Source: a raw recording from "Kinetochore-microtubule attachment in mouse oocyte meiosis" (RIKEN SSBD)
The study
The authors ask how the stability of attachments between kinetochores and spindle microtubules is regulated in space and time during meiosis I in mouse oocytes, looking at Aurora B/C kinase, PP2A-B56 phosphatase, Cdk1 and BubR1.

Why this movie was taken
It is one of a set of live recordings of oocytes expressing mEGFP-BubR1, either wild type or a mutant (called 3A in the archive). Which form this oocyte had is not recorded, and the file name does not settle it. It was not chosen for what it shows and may be uneventful. Left: confocal fluorescence, a maximum projection of 17 planes 1.5 µm apart, so depth is lost; green is mEGFP-BubR1, magenta is H2B-mCherry (chromosomes). Right: transmitted light, middle plane only. Field 30 µm, 0.068 µm per pixel. 63 frames about 15 min apart, 0 to 928.5 min; 23 are missing and black. The stage at the first frame is not recorded. Contrast is fixed per channel for this movie, so a weak channel can show mostly background; bleaching is uncorrected. Jumps of the whole field are probably re-centring.

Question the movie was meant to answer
Where and when does BubR1 signal appear relative to the chromosomes, and how do the chromosomes behave over time?

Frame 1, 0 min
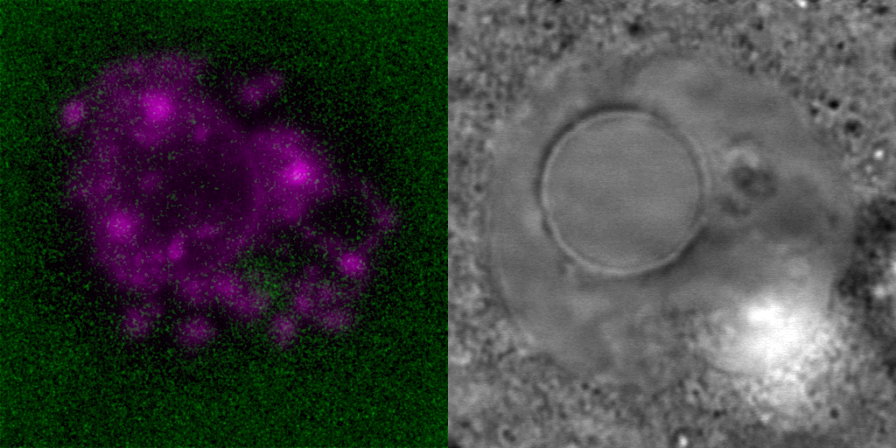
This is a mouse oocyte still arrested in prophase of meiosis I. Its germinal vesicle, the large oocyte nucleus, is intact: a smooth nucleoplasm about 24 µm across, bounded by granular cytoplasm, holds a round nucleolus of about 11 µm. H2B-mCherry shows uncondensed chromatin spread through the nucleus and around the nucleolus, whose core is dim. The brighter spots are probably chromocentres, where pericentromeric heterochromatin from several chromosomes clusters, so individual bivalents cannot yet be picked out.

mEGFP-BubR1 appears as a weak haze in the cytoplasm and is lower over most of the nucleus, consistent with exclusion by the envelope. No kinetochore-like spots stand out. The faint patch within the nuclear outline is unexplained; it could be cytoplasm above or below the nucleus, since depth is projected.

In mouse oocytes generally, rising Cdk1 activity breaks down the envelope, the chromosomes condense, and a spindle assembles without centrioles. BubR1 then reaches kinetochores, where it supports the checkpoint and recruits PP2A-B56, which counters Aurora B/C phosphorylation and stabilises microtubule attachments. The 3A form presumably disrupts that recruitment, but this oocyte's form is unknown. The recording can therefore test when BubR1 loads and whether bivalents align and separate.

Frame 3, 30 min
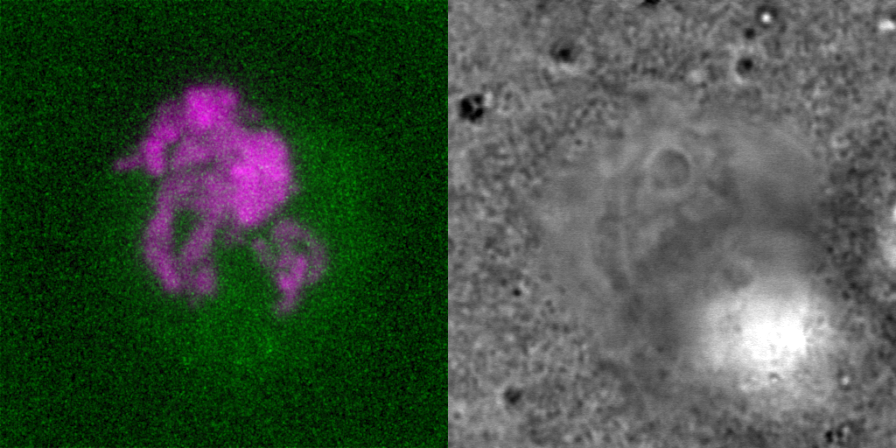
The oocyte has left prophase arrest and broken down its germinal vesicle within these 30 minutes, as expected when Cdk1 activity rises. The smooth nuclear boundary has become irregular, and the 11 µm nucleolus has disassembled, leaving at most a round remnant of about 3 µm. Much of the former nucleoplasm is still free of granules, so organelles have not yet moved in, although soluble protein can.

mEGFP-BubR1 now fills the space around the chromosomes and is slightly brighter there than in the outer cytoplasm. Loss of the envelope barrier explains its entry; the excess may reflect the lack of organelles, or weak binding to structures there. No discrete kinetochore spots stand out from the noise, so loading is not yet demonstrated.

The chromatin has condensed into brighter, thick strands and gathered into a clump with trailing arms, about 15 µm across. Bivalents still overlap, and no alignment is evident. Early microtubules probably help gather them, but are unlabelled.

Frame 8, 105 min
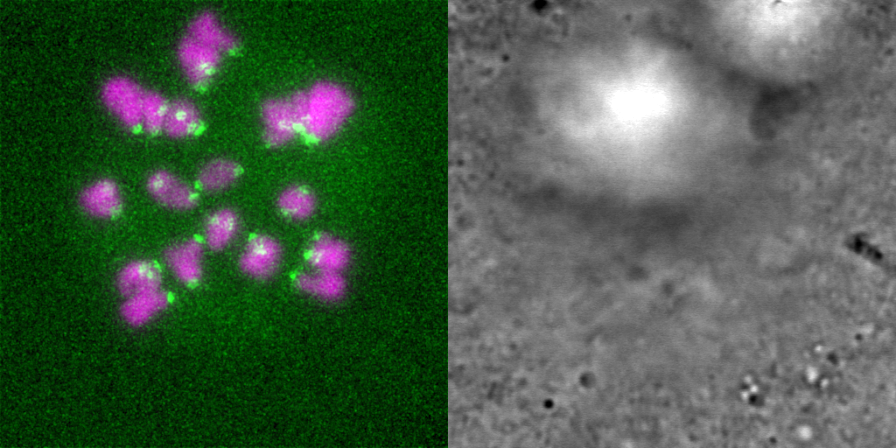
The oocyte has entered prometaphase I: its chromatin clump has resolved into compact, separate bivalents, and BubR1 has loaded onto kinetochores. Condensin and topoisomerase II probably drove this individualisation, while a growing microtubule ball pushed the bivalents apart. They now spread over about 20 µm in projection, in roughly a dozen masses; overlap probably hides some of the expected 20.

mEGFP-BubR1 forms bright spots at bivalent ends and edges, well above the cytoplasmic haze, which settles the earlier doubt about loading. It began somewhere within these 75 minutes. Several outer bivalents carry their spots on the inward side, with arms outward, as expected if kinetochores contact a central microtubule mass. A few inner ones have spots at opposite ends, fitting the two homologous kinetochore pairs, though this does not prove stable bi-orientation.

No metaphase plate exists yet. Strong BubR1 fits kinetochores still lacking stable attachments, but does not reveal this oocyte's form, because a mutant defective only in PP2A-B56 binding could also load.

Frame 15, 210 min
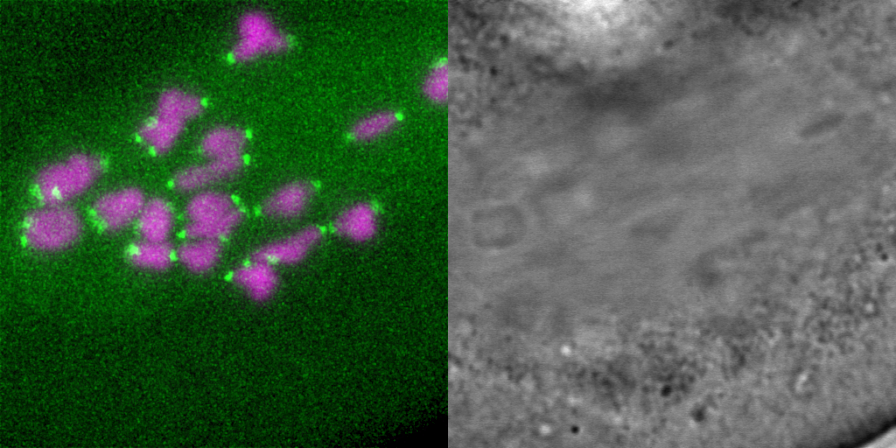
The spindle has probably become bipolar, and many bivalents now bi-orient along it without aligning at its equator. Until 135 min they kept a rounded scatter; by 180 min several were stretched. Now they spread along one oblique axis for at least 29 µm, with one cut off by the field edge. A granule-free, faintly streaked band runs the same way in transmitted light, as expected for microtubule bundles excluding organelles. Motors sliding antiparallel microtubules probably drove this elongation.

Several bivalents lie roughly parallel to that axis, with mEGFP-BubR1 spots at opposite ends and chromatin drawn out between them. This implies opposing tension on homologous kinetochores, still joined by chiasmata. Others remain rounded or tilted, so attachment is uneven.

BubR1 remains bright even on stretched bivalents, so tension has not removed it. A second, diffuse BubR1 pool fills the granule-free band, where its signal is about 1.7 times that of the granular cytoplasm in the displayed image. It may bind spindle structures, or soluble protein may simply fill space that organelles leave free.

The bivalents' axial scatter could be ordinary prometaphase or poor attachment stability, including from the 3A form; later alignment would help distinguish these.

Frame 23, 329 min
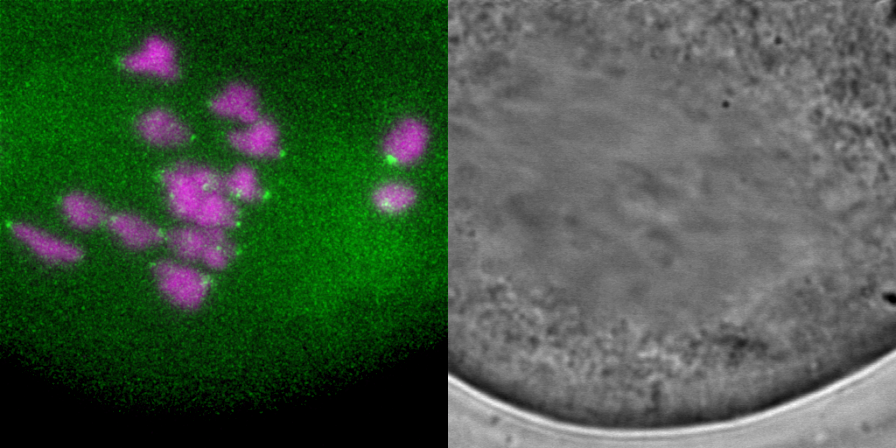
The spindle is congressing its bivalents, but incompletely. By 285 min most had gathered into a loose band across the spindle's long axis, still ragged at 329 min, with stretched bivalents lagging on one side. Stragglers occur toward both ends of the spindle: at 285 min a rounded bivalent with very bright mEGFP-BubR1 lay beyond one face of the band, and at 329 min two lie about 13 µm beyond the other, where the granule-free spindle region ends, so they are probably at a pole. The upper one carries its BubR1 on one side, facing inward, as expected if both kinetochore pairs engage the same pole or lack stable attachment. Homologues have not separated.

Kinetochore BubR1 has dimmed on most central bivalents since 255 min, yet stays strong on that polar one. Bleaching may contribute, but the diffuse BubR1 in the spindle region barely changed, so kinetochores are probably losing BubR1 as attachments mature. That diffuse pool is now brightest in the half-spindle toward the polar pair. Kinetochores at the poles could keep the checkpoint active.

Alignment this late shows that many attachments can bi-orient. The stragglers suggest unstable attachment, though not which BubR1 form is present.

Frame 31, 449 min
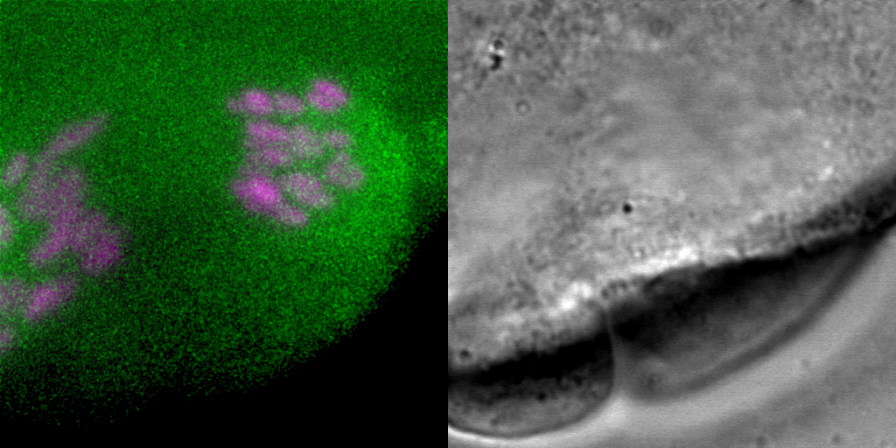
The oocyte has entered anaphase I: homologues that were still together at 434 min have separated by 449 min into two groups about 16 µm apart, one cut off by the field edge. The anaphase-promoting complex probably triggered this by activating separase, which cleaves cohesin along the arms and releases the chiasmata.

Alignment improved only partly beforehand. At 374 and 389 min most bivalents formed a band, with one outlier toward each pole. By 434 min the outlier on the cortical side was no longer apart, but one on the other side still was, with strong mEGFP-BubR1 facing the band. Any checkpoint signal from it was insufficient to hold anaphase, as reported for mouse oocytes with a few misaligned bivalents (PMC3898714). Missegregation is a risk, but overlap and cropping prevent counting.

The spindle also neared the cortex: the chromosome mass lay about 15 µm from the oocyte edge at 329 min and about 11 µm at 434 min in projection, with one spindle end almost reaching the edge.

BubR1 spots have vanished from the separated chromosomes, fitting release as Cdk1 activity falls, though H2B is also dimmer, so depth may contribute. The diffuse pool persists and is concentrated poleward of the set nearest the cortex. The cortex bulges into two lobes with a cleft lying between the two sets, probably the actomyosin remodelling of early cytokinesis; a completed polar body is not established.

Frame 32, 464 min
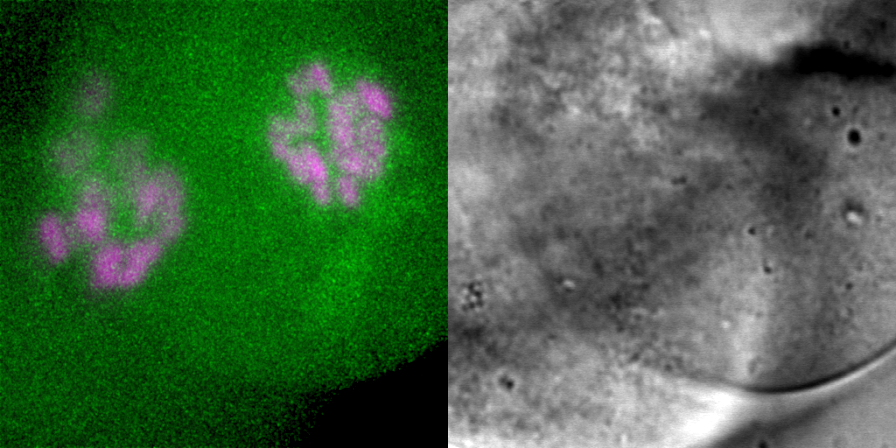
The oocyte is in late anaphase or telophase I and is dividing its cytoplasm. Its two chromosome sets remain about 15 µm apart, much as at 449 min, so most of the separation was finished by then. Each set has closed up into a ring-like cluster with a chromatin-poor centre. Microtubules converging on each pole probably gather the chromosomes this way, and a tilt of the spindle may make the rings easier to see.

With both sets now in view, no chromatin bridge or laggard is evident between them. The far set has a few faint, outlying chromosomes off to one side of the division axis, which could be loosely gathered or near the edge of the imaged depth. Overlap still prevents counting, so missegregation remains possible.

The cleft has become a notch in the cell's outline, where a rounded lobe richer in mEGFP-BubR1 meets dimmer, granular cytoplasm, probably the main oocyte. One set lies well inside this lobe; the far set overlaps its inner side in projection, so its compartment cannot be judged. The lobe is probably the emerging polar body, although separation is not shown.

BubR1 has no clear kinetochore spots. Its diffuse pool is enriched around and between the sets, probably in the anaphase spindle region. H2B is clear on most chromosomes, so depth alone is now a weaker explanation for the missing spots.

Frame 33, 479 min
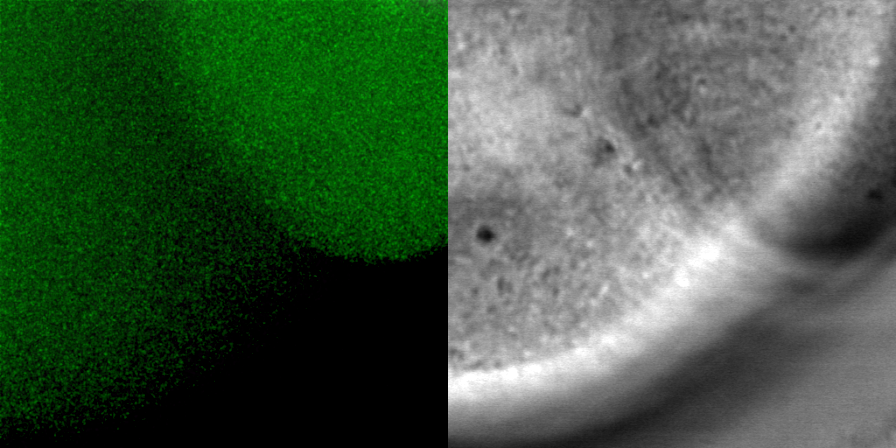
The oocyte is probably in cytokinesis, with a furrow dividing its cytoplasm. Two compartments of diffuse mEGFP-BubR1 flank a much dimmer band, and a seam in transmitted light follows the same line inward from a notch in the cell's outline. This continues the notch seen at 464 min. An actomyosin ring, activated through RhoA by the anaphase spindle, would pinch the cortex this way.

The rounded compartment, brighter in BubR1 and at least 19 µm across, could be the forming first polar body; the other holds the coarsely granular cytoplasm expected of the oocyte. Neither is fully in view, so their relative volumes are unknown. The dim band is not black, so a cytoplasmic connection may persist, though out-of-focus light could also explain it. A neighbouring oocyte is less likely, because no zona pellucida separates the compartments.

Neither chromosome set is visible, almost certainly because the field or focus moved. This frame therefore cannot show which set lies in which compartment, or whether BubR1 has returned to kinetochores.

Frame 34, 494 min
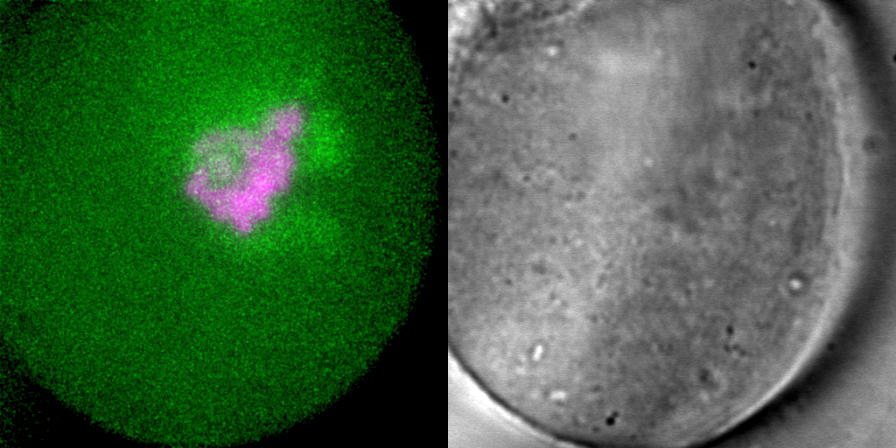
The oocyte has placed one chromosome set inside a rounded lobe roughly 30 µm across or slightly more, probably the forming first polar body. That width alone is not abnormal: in another study, control polar bodies averaged about 41–43% of the oocyte's diameter (PMC7341875), or roughly 32 µm for an oocyte of 75–80 µm. The upper part of the lobe lies beyond the field, so its full size and any remaining cytoplasmic connection are unknown.

The chromosomes have packed into a mass about 10 µm long, curved around a chromatin-poor centre. This keeps the ring-like arrangement seen at 464 min, but individual chromosomes no longer stand out. Telophase clustering as microtubules reorganise probably explains this, although a different viewing angle could contribute.

mEGFP-BubR1 is clearly enriched in broad, soft patches beside the chromosomes and inside the ring, at roughly 1.7 times the signal near the lobe's margin in the displayed image, without clear kinetochore spots. It may be lingering around spindle remnants or filling organelle-poor cytoplasm; either differs from renewed kinetochore loading. The partner set is not visible, so equal segregation cannot be judged.

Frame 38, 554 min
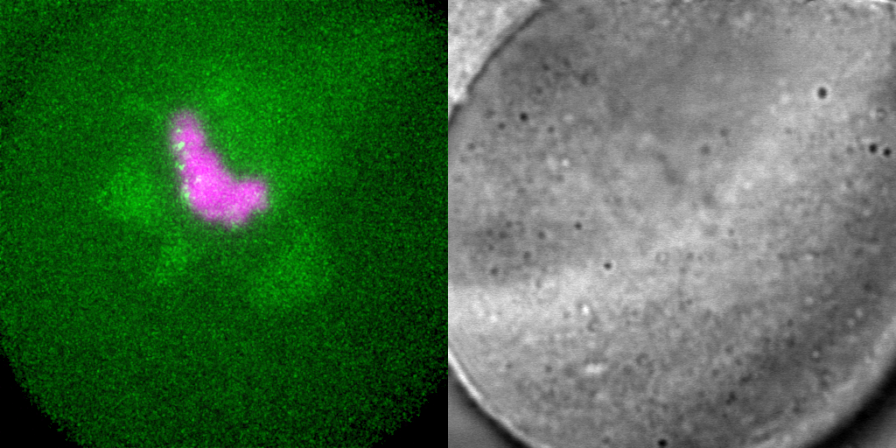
The chromosomes in this lobe are probably entering meiosis II: small, sharp mEGFP-BubR1 spots, absent at 524 min, now line one edge of the mass, probably at kinetochores. Mouse oocytes normally rebuild Cdk1 activity between divisions without DNA replication, and renewed Cdk1 and Mps1 signalling could recruit BubR1 to kinetochores that lack mature attachments. If the edge faced the meiosis I pole, the one-sided pattern would reflect sister kinetochores having pointed that way.

The ring opened into a V by 509 min and a bent bar by 524 min, perhaps as microtubules reorganised, though rotation could contribute. The chromosomes remain packed, with no resolved metaphase II plate or nuclear membrane.

Several of the soft BubR1 patches now lie a few micrometres from the chromatin, unlike the spots, so they probably mark cytoplasmic or spindle-associated protein.

The lobe's visible margins suggest a rounded cell roughly 30 µm across, with granular material, perhaps the oocyte, beyond one edge. This is within the range expected of a first polar body, though parts of the margin are outside the field and one view cannot give its volume.

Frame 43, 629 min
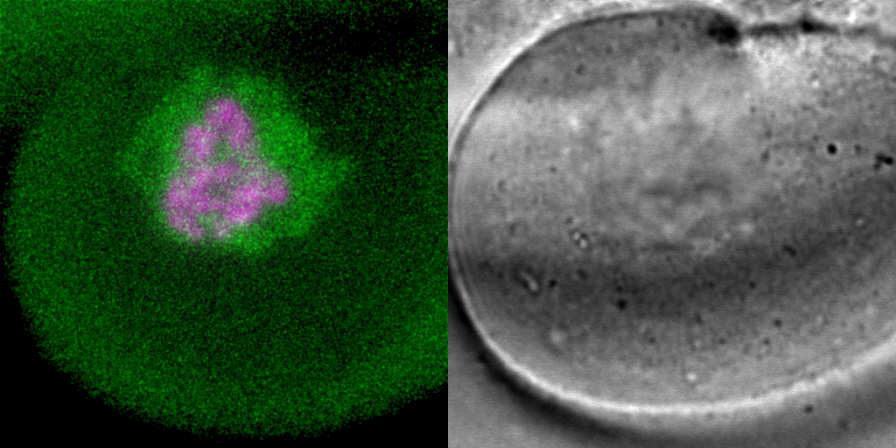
The chromosomes in this lobe have loosened rather than forming a metaphase II plate. The packed bar began opening by 584 min, and is now a lobed, roughly triangular mass about 9 by 10 µm with chromatin-poor gaps. Microtubules rebuilding around it could be pushing chromosomes apart, as in prometaphase II. H2B-mCherry looks dimmer, but it covers a larger area and its summed signal has not fallen since 554 min, so unpacking of overlapped chromosomes explains the change better than bleaching; partial decondensation, common in polar bodies, would also fit.

mEGFP-BubR1 spots remained detectable through 599 min and are not clear now. The earlier proposal of meiosis II entry is therefore less secure: kinetochores may have released BubR1, or focus or the surrounding haze may hide it. Meanwhile, the separate soft patches have given way to a cloud about 15 µm across around the chromatin, probably a forming spindle region or organelle-poor cytoplasm. It shows no smooth nuclear boundary.

The lobe now looks elongated, about 27 µm across its short axis, with a notch and seam separating it from adjacent BubR1-containing cytoplasm. Its long axis leaves the field, so it may be a large polar body, but neither that nor abscission is proven.

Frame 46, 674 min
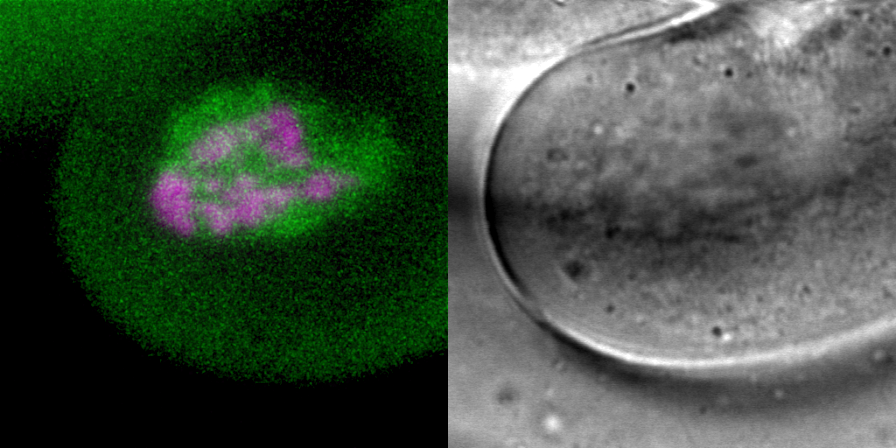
The chromosomes in this lobe are spreading along an elongating spindle-like region, which favours prometaphase II over the partial decondensation considered at 629 min. The chromatin barely changed by 644 min; by 659 min its gaps had opened, leaving an upper arm and a lower row. At 674 min it spans about 13 by 9 µm and includes compact, bright clumps, whereas decondensing chromatin should look more diffuse.

The mEGFP-BubR1 cloud has lengthened with it, to about 17 by 11 µm, and tapers at one end. Dark granules line its lower flank, as expected if microtubules exclude organelles. Sliding of antiparallel microtubules could drive this elongation and carry chromosomes outward, although rotation may contribute and microtubules are unlabelled.

No metaphase plate has formed, and no kinetochore spots stand out from the cloud. Attachments may therefore be poorly organised, but this cannot distinguish the 3A form from the limited spindle-building capacity of a polar body. Sister chromatids have not visibly separated into two sets.

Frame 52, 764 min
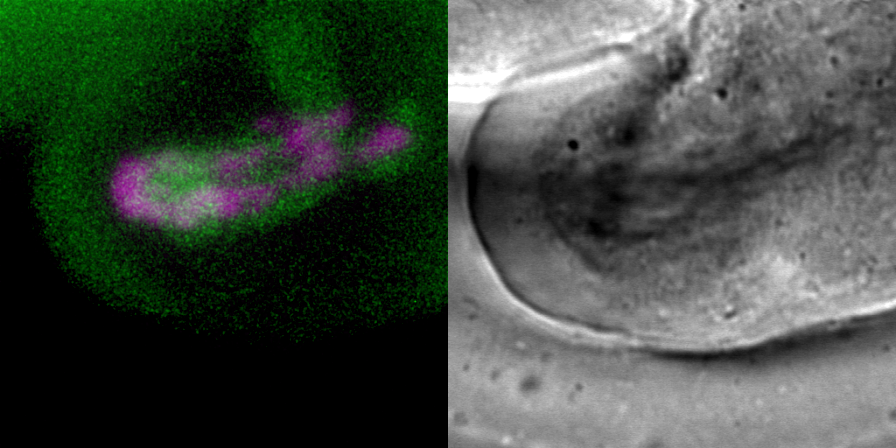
The chromosomes are still being drawn out along the spindle-like region without aligning. Their chromatin has lengthened steadily, from about 14 to 18 µm by 719 min and about 21 µm now, while narrowing. One end forms a loop around a BubR1-containing core; a clump at the other is nearly detached. Over 90 minutes this is far slower than the anaphase I separation, and chromatin fills the stretch between, so microtubule sliding with poorly balanced attachments is likelier than anaphase II. Passive stretching by cytoplasmic flow is possible.

mEGFP-BubR1 still shows no kinetochore spots, so checkpoint recruitment is not evident, though blur could hide weak spots. The lobe is also losing diffuse BubR1: the signal beside the chromatin has fallen by nearly half since 674 min, while the adjacent compartment has kept its own. Bleaching alone would not spare the neighbour, so degradation, slow leakage or thinning of the lobe is more likely.

The lobe has also sorted its cytoplasm: dark granules have drawn in around the spindle, leaving a clear cortical cap about 5 µm deep. BubR1 haze is stronger in that cap and weaker in parts of the granular zone, so organelle crowding can dilute it. The lower margin now bends inward, facing the notch on the upper side, perhaps from cortical contraction, but no furrow is established.

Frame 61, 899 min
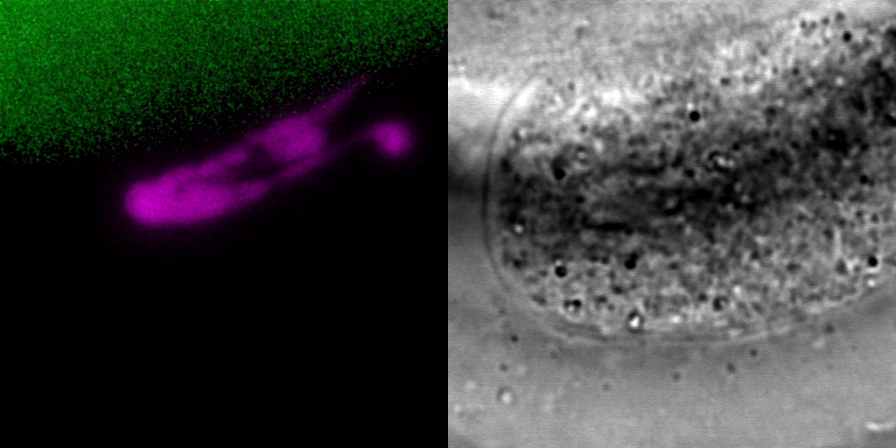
The lobe has probably died by lysis between 854 and 899 min. Its diffuse mEGFP-BubR1, already declining, has vanished while the adjacent compartment keeps its own, so bleaching or a general dimming cannot explain the loss. A ruptured plasma membrane would release soluble protein but retain chromatin, which is what remains. Granules that had been drawn inward now fill the lobe coarsely up to a faint margin, consistent with a collapsed cytoskeleton. The neighbour's survival implies that no open cytoplasmic bridge remained, supporting completed abscission. Polar bodies commonly degenerate, but imaging damage is possible.

Before this, the chromatin reached about 24 µm by 794 min and then changed little through 854 min, so the stretching had nearly stopped, although its outer clump sometimes touched the field edge. Two rounded BubR1-rich patches without H2B flanked it; the upper one overlies granules, so clear cytoplasm does not explain it. Facing indentations at 794–824 min gave the lobe a shallow waist about 18 µm wide, no longer visible by 854 min, perhaps a contraction that failed or relaxed.

The chromatin then shortened to about 20 µm, probably as spindle forces failed. H2B-mCherry is brighter and smoother over a smaller area, suggesting compaction, although clearer cytoplasm could contribute. A thin strand joins the outer clump to the main mass, so sister separation was never completed here.

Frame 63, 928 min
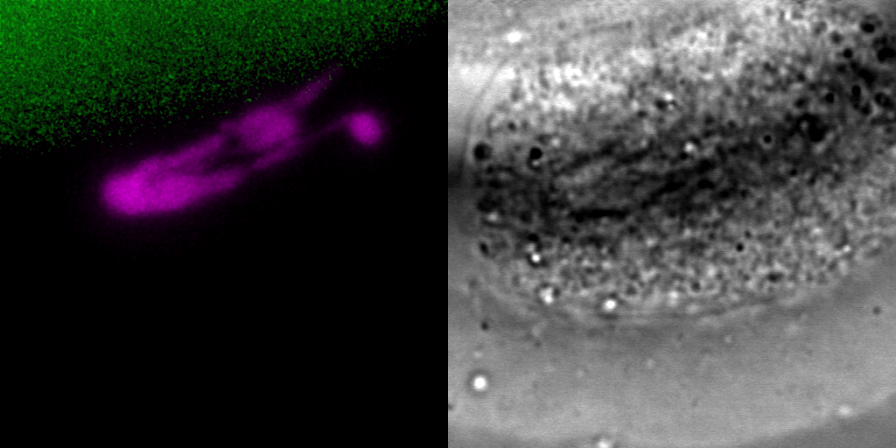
The lysed lobe is now inert, which strengthens the conclusion that it has died. Its granules have kept their positions relative to one another for about 30 minutes, moving only with the whole field, whereas living cytoplasm would normally stir them over that time. Their changed contrast at 928 min fits a focus shift. The chromatin also keeps its loop, thin strand and outer clump at about 20 µm long, so the recoil was over by 899 min. With no sign of active force, it probably sits passively in coagulated cytoplasm.

mEGFP-BubR1 has not returned to the lobe, while the adjacent compartment retains its diffuse signal, so the membrane barrier between them still holds.

Across the recording, BubR1 loaded onto kinetochores by prometaphase I, dimmed on most aligned bivalents, persisted on stragglers and left by anaphase I. Incomplete alignment is compatible with impaired attachment stability, but does not identify the BubR1 form, and the second division was never completed in this lobe.

